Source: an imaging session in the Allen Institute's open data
# Deep neurons echo the picture that has gone, upper neurons flag the one that is new

When a picture vanishes, much of the visual cortex quietens. In this mouse, about a third of the deeper neurons did the opposite. They became active on the blank screen, and which of them did so depended on which picture had just disappeared. Only 100 µm nearer the surface such cells were rare. The neurons there stood out for something else: they answered a changed picture about twice as strongly as a repeated one, against 1.4 times for the deeper cells.

The mouse held a second surprise. It was rewarded for licking when the picture changed, but its legs gave the answer first. It ran in time with the flashes, speeding up after a repeat and braking for a change, and early in the session it often braked for changes that it never reported with a lick.

## The circuit and the task

Primary visual cortex receives signals from the eye by way of the thalamus, chiefly in layer 4. Layer 4 drives layers 2 and 3 above it, which project to other cortical areas. Layer 1, at the surface, holds a sparse population of inhibitory neurons. To notice that a picture differs from one seen half a second earlier, some part of this pathway or its targets must keep a trace of the earlier one. That trace could be continued firing, or it could be adaptation, a temporary weakening of recently used cells and synapses.

This Allen Institute session followed 3,697 neurons in a six-month-old female mouse, at eight depths from 42 to 270 µm beneath one patch of cortex 400 µm wide. Excitatory and inhibitory neurons alike carried jGCaMP8s, a calcium indicator, here concentrated in the cell body. Activity is given as a percentage change from resting fluorescence. "Upper" neurons are the 1,578 at 79 to 156 µm, in layer 2/3. "Deep" neurons are the 1,482 at 199 to 270 µm, probably in and around layer 4, although the layers were not confirmed. Cell bodies at 270 µm were larger and sparser, so that plane may reach the top of layer 5.

The session came from a late stage of training, though how well the mouse knew these particular pictures is not recorded. For an hour, one of eight natural pictures flashed for 0.25 s, with 0.5 s of grey between flashes. The picture changed 206 times, and 198 flashes were omitted. Leaving aside five free rewards, the mouse caught 54% of changes and licked at 12% of comparable repeats. Its performance was uneven: it caught 1 of 47 changes during a ten-minute lapse, and later 75 of 92 during its best half hour, when it also licked at about 22% of repeats.

## What the neurons did

### 1. A third of deep neurons respond after the picture has gone

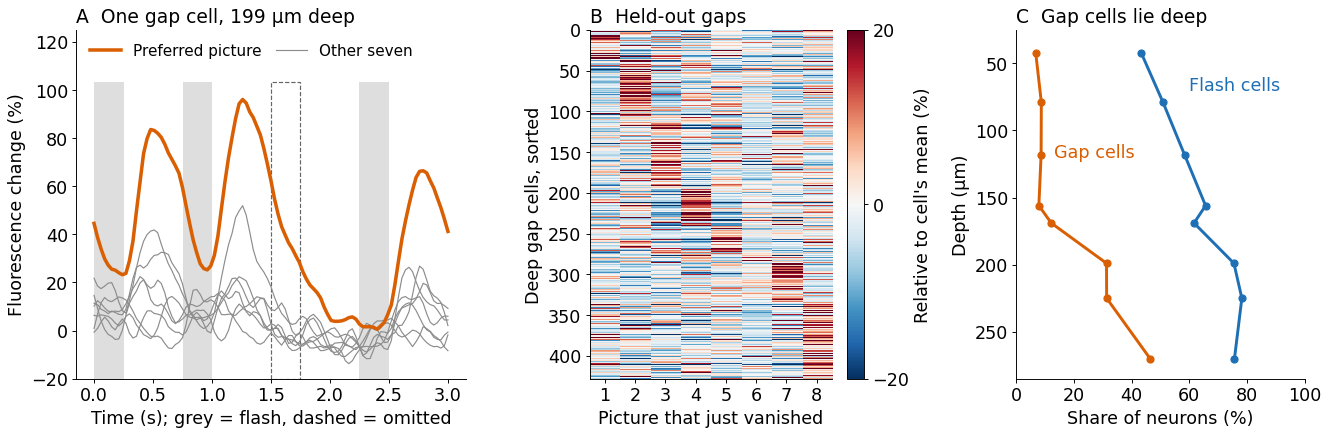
Most neurons were ordinary "flash cells", whose activity rose reliably during at least one picture. They made up 58% of upper and 77% of deep neurons. Responsiveness is known to increase with depth in this area (O'Herron et al., 2020, eNeuro).

"Gap cells" rose reliably from the flash to the grey interval after at least one picture, by 5% or more. Their share changed much more steeply with depth. It was 7 to 9% at every depth down to 156 µm, 12% at 169 µm, 31% at 199 and 225 µm, and 46% at 270 µm. Overall, 35% of deep neurons and 8% of upper neurons were gap cells. No neuron qualified when the timing was scrambled. Part of the rise was simple recovery from suppression, but 22% of deep and 5% of upper neurons also climbed at least 5 percentage points above their level on a plain grey screen before the task.

Deep gap cells were selective, with 78% responding after only one or two of the eight pictures. The picture that a cell favoured in half of the trials also left it most active in the other half for 53% of cells, where chance would give 12.5%. Gap and flash responses could share a neuron, since 63% of deep gap cells were also flash cells. But a cell's preferences during and after the flash were largely unrelated (median correlation −0.06), although each was highly repeatable (about 0.9).

The depth difference survived among equally noisy cells, and it was present without any correction for glow from surrounding tissue, which dilutes every response (21% against 4%). Body movement is an unlikely source, because the mouse ran with much the same rhythm for all eight pictures. Selective gap activity also remained when it stood still, at about 40% of its running size. Flash responses shrank by a similar factor.

The likeliest mechanism is rebound. Gap cells were typically held down during the very picture they later responded to, and 70% of the deep ones dimmed even on its first flash. A picture may suppress certain inputs, which overshoot when it is removed, much as in an afterimage. Their concentration near the thalamic input layer suggests that the rebound is inherited from the retina or thalamus, but that is a guess.

### 2. The echo grows with repetition and outlasts a missing flash

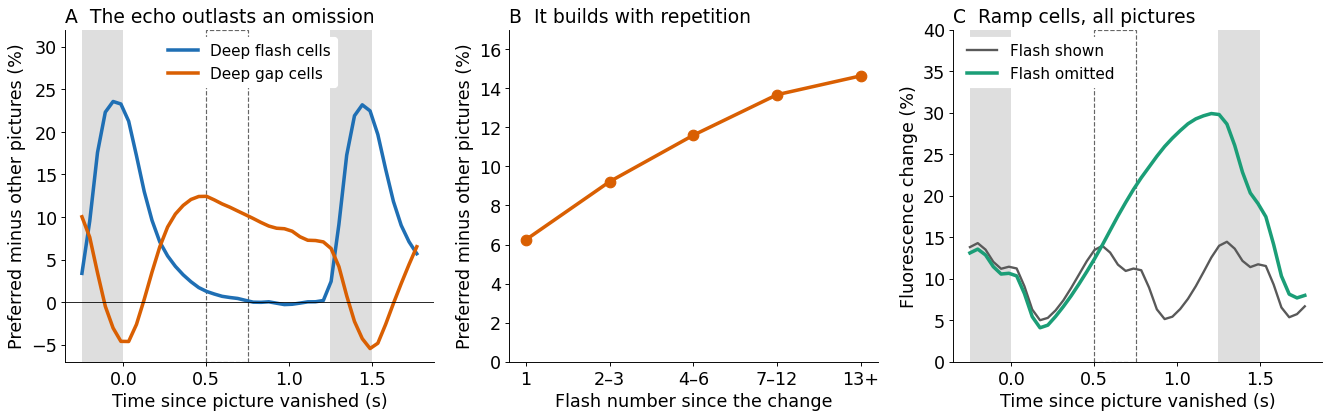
Omitted flashes stretched the grey interval to 1.25 s and showed how long this echo lasts. In deep flash cells, the advantage of the preferred picture over the others peaked at 24 percentage points and was almost gone half a second after the picture vanished. In deep gap cells it was then just reaching its peak of 12 points. At 1.2 s it still stood at 7 points, and the next flash ended it.

Cells varied widely. Among those with a strong echo, nearly half kept more than half of it to the end, while others, like the example in the first figure, faded early. Calcium also outlasts spikes. The extra firing inferred from it had fallen to about a quarter by 0.75 to 1 s, so the echo is best pictured as a fading trace.

The echo accumulated over successive flashes. With the mouse running, it measured 6 points after the first flash of a picture, 12 after the fourth to sixth, and 15 from the thirteenth onward. It also grew when the mouse was slow or stationary. This gradual growth fits a rebound from slowly accumulating adaptation.

Delayed, stimulus-selective responses lasting about two seconds have been recorded in mouse visual cortex after flashed gratings, although there they were common in layer 2/3 (Funayama et al., 2015, PLoS Biology). This session shows late activity after natural pictures, during a task, with a steep dependence on depth.

Nothing here shows that the mouse uses the echo as its working memory. Deep neurons identified the last picture almost perfectly before both caught and missed changes (100% and 98%). Nor did they have a monopoly on the information. Late in an omission, the picture could be identified on 82% of trials from deep neurons and on 90% from upper neurons. In upper neurons much of that signal may be calcium left over from the flash, because their flash cells stayed bright without detectable extra firing.

### 3. Other neurons keep climbing through a missing flash

About one neuron in ten (351) was more active late in an omission than at the end of an ordinary gap. These "ramp cells" made up 15% of the neurons at 42 µm, 6% of upper neurons and 13% of deep neurons. The ramp was largely indifferent to the picture, and 91% of these cells climbed after at least seven of the eight. About a fifth of deep gap cells also ramped.

The climb began about 0.2 s after the picture vanished, well before the next flash was due, passed through the expected moment without a jump, and was levelling off by 1.2 s. It was just as large in the 15 omissions during which the mouse stood still. A similar number of neurons (336) declined, so the population average barely moved.

These cells therefore seem to be released from suppression by the last flash, overshooting the level they held before the task, with little sign of surprise at the missing one. Electrical recordings in the same task show similarly uninterrupted ramps (Nitzan and Buzsáki, 2025, Science Advances). Inhibitory neurons that express the peptide VIP are known to ramp in this way (Garrett et al., 2020, eLife). They may account for some of the superficial ramp cells, but cell types were not identified here.

### 4. The contrast between new and repeated pictures grows toward the surface

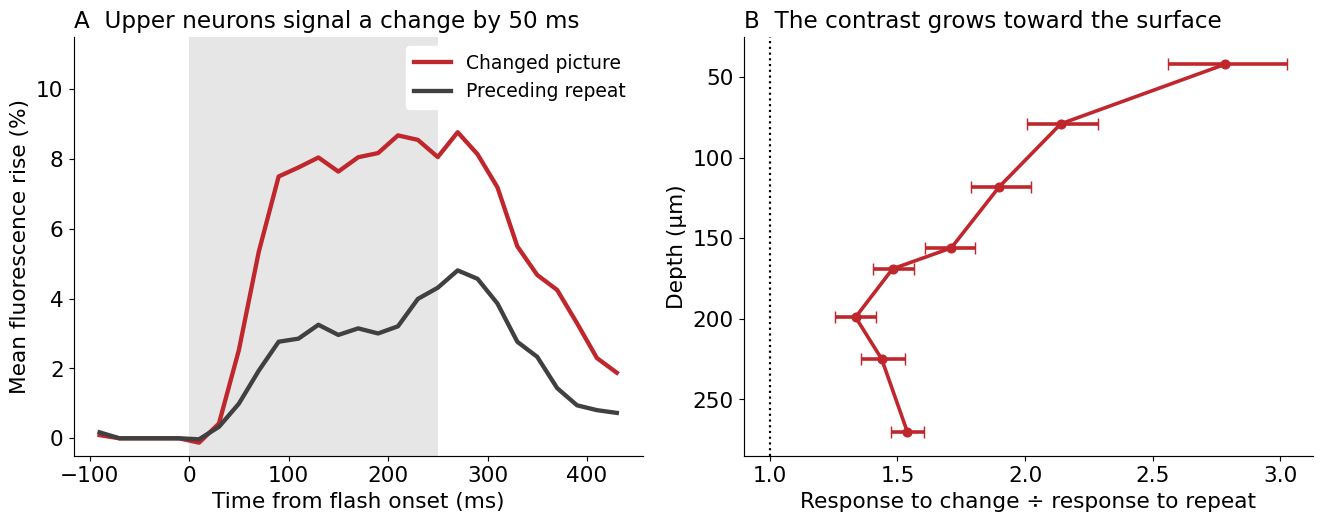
Flash cells at every depth responded more to a picture when it had just replaced another than when it had been repeating. The ratio was 1.3 at 199 µm and rose steadily upward, to 1.7 at 156 µm, 2.1 at 79 µm and 2.8 among the 60 or so flash cells at 42 µm, probably in layer 1. Upper flash cells averaged 1.9 (95% interval 1.8 to 2.0) and deep ones 1.4 (1.4 to 1.5). The trend did not continue downward, as the ratio was 1.5 at 270 µm. Counting all neurons gave higher ratios and a smaller difference, 2.4 against 2.0. Leftover calcium does not explain the gradient, since the inferred firing of flash cells gave 2.5 against about 1.8.

The extra response appeared about 50 ms after picture onset in both groups, essentially with the first visual response and before the mouse had altered its running. It was also brief. By the second flash, upper neurons were back at their usual level. Part of that drop may come from the mouse stopping to drink, because after changes that drew no lick the second response was still 1.3 times normal.

So early a difference suggests that the pathway is already adapted when the picture arrives. On that account, a changed picture would use rested synapses, and a repeat tired ones. If each relay adapts a little, the contrast should grow from layer 4 upward, as it did here. Models with weakening synapses reproduce both neural responses and mouse errors in this task (Hu et al., 2021, PLoS Computational Biology). The session cannot exclude a contribution from inhibition or from feedback set up before the flash.

## What the mouse did with the signal

### 5. The legs answer 400 ms before the tongue

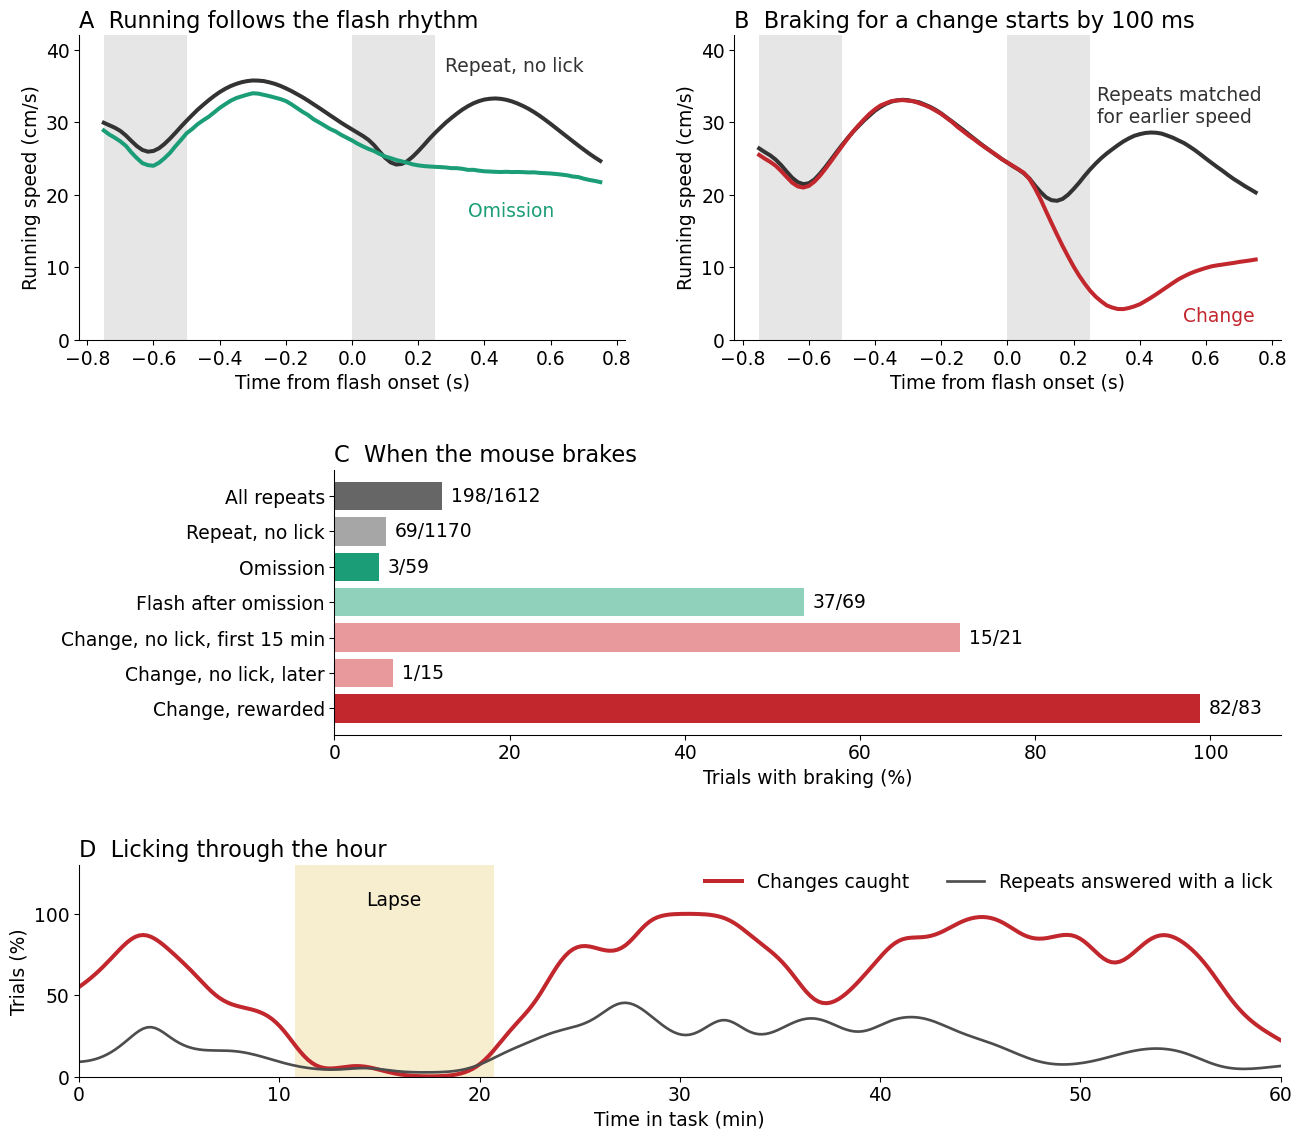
The mouse ran for 83% of the task, and its speed swung with the flashes. On repeats without licking, speed peaked at about 35 cm/s some 0.3 s before each flash and fell to 25 cm/s by 0.13 s after onset.

What followed depended on the screen. After a repeat the mouse accelerated again. After a change it braked hard, and on trials matched for earlier speed the two curves separated by about 100 ms. After an omission it did neither, and coasted at reduced speed. A repeated picture thus seemed to act as a signal to carry on. The slowing before each flash looks like preparation, though it could also be the waning of the previous surge.

The order of events was a cortical change signal at about 50 ms, a change in running at about 100 ms, and the first lick at a median of 510 ms. Neural activity just before the lick therefore comes from an animal that is already responding.

Braking, meaning at least a halving of speed, accompanied 82 of 83 caught changes that began with the mouse running. It also followed 16 of 36 changes that drew no lick for at least 1.5 s (44%), against 6% of repeats without a lick. Nearly all of these came early: the mouse braked for 15 of 21 such changes in the first 15 minutes and for only 1 of 15 afterwards. At least some early misses were changes that the mouse had registered.

The lapse unfolded in two steps. In its first three minutes the mouse caught none of 13 changes, yet it braked for nine and kept its running rhythm. Then the mouse often stood still, and even when it ran the rhythm faded, from a swing of 13 cm/s to about 3. In this one lapse, licking gave out before visually guided running did.

### 6. The cortical change signal survives a miss and only weakly predicts action

Upper flash cells responded 1.9 times as strongly to a change as to the preceding repeat, whether the mouse caught the change or did not lick at all. Deep flash cells gave ratios of 1.4 and 1.5. Even during the lapse, the population identified virtually every repeated picture correctly.

Absolute responses in upper neurons were nonetheless about a fifth smaller on the missed changes, as were those to the preceding repeats. A response level that only 12% of repeats exceeded was reached by 85% of caught changes and 58% of missed ones. The mouse was more often slow or still before a miss, and with running trials alone the shortfall was 12%. Many misses therefore probably arose beyond this patch of cortex, but a weaker visual response may have contributed to others.

The link to action on repeats was slight. The mouse braked on about 17% of the flashes that drew the strongest quarter of early responses, and on about 10% of those that drew the weakest quarter, after allowing for the picture, earlier speed and earlier activity. Upper and deep neurons were alike in this. The correlation with subsequent speed was only about −0.07, at the edge of chance, and neither group usefully predicted false licks.

One result sits badly with the idea that the mouse simply brakes when the cortical response is large. The flash after an omission drew only 1.2 times the usual response from upper flash cells, far less than a change did. Yet the mouse braked on 54% of those flashes, against 12% of all repeats, and licked on 25%, about twice its usual rate of false licks. Extra licking after omissions is known in this task (Hu et al., 2021). Perhaps the long blank lowers the threshold for acting, or the decision draws on neurons outside this sample.

### 7. Single cells drift while the population code holds

Between the first and last 20 minutes, 61% of flash cells kept the same best picture. Two sets of trials interleaved in time agreed for 75%, so the shift exceeded trial-to-trial noise. Gap cells shifted by a similar amount (58% against 72%). The difference remained in flash cells when only periods of fast running were compared.

The population was nonetheless stable. Activity patterns from the first 20 minutes identified 99.8% of repeated flashes in the last 20. With thousands of neurons sharing the job, shifts in individual cells cost almost nothing. The focal planes moved by less than 4 µm, but changes in gaze or arousal could explain the drift as well as plasticity could.

Arousal itself could not be measured, because no pupil or eye-position traces were available. The whole population did brighten and dim together over minutes, loosely following lick rate, in a way that resembled waves of arousal. However, nearly silent cells brightened as much as active ones, by 15% against 14% between dim and bright periods. Most of that wave is probably optical, perhaps related to blood flow. It explains little of the smaller responses on missed changes, when the cells were only about 3% dimmer.

## What this suggests about the circuit

In this one mouse, a small block of cortex carried two after-effects of the same picture. Deep neurons gave a selective echo that grew with repetition. Upper neurons seldom echoed, but discounted repeats more strongly. Both could stem from adaptation, seen as rebound near the input and as a sharper change signal one relay later.

Whether the echo helps the upper layers to discount a repeat, or is a by-product that they filter out, remains open. Silencing deep neurons only during the grey interval could separate those possibilities. In a mouse like this one, the running wheel would reveal the result sooner than the lick spout, and on some trials that the spout would miss.

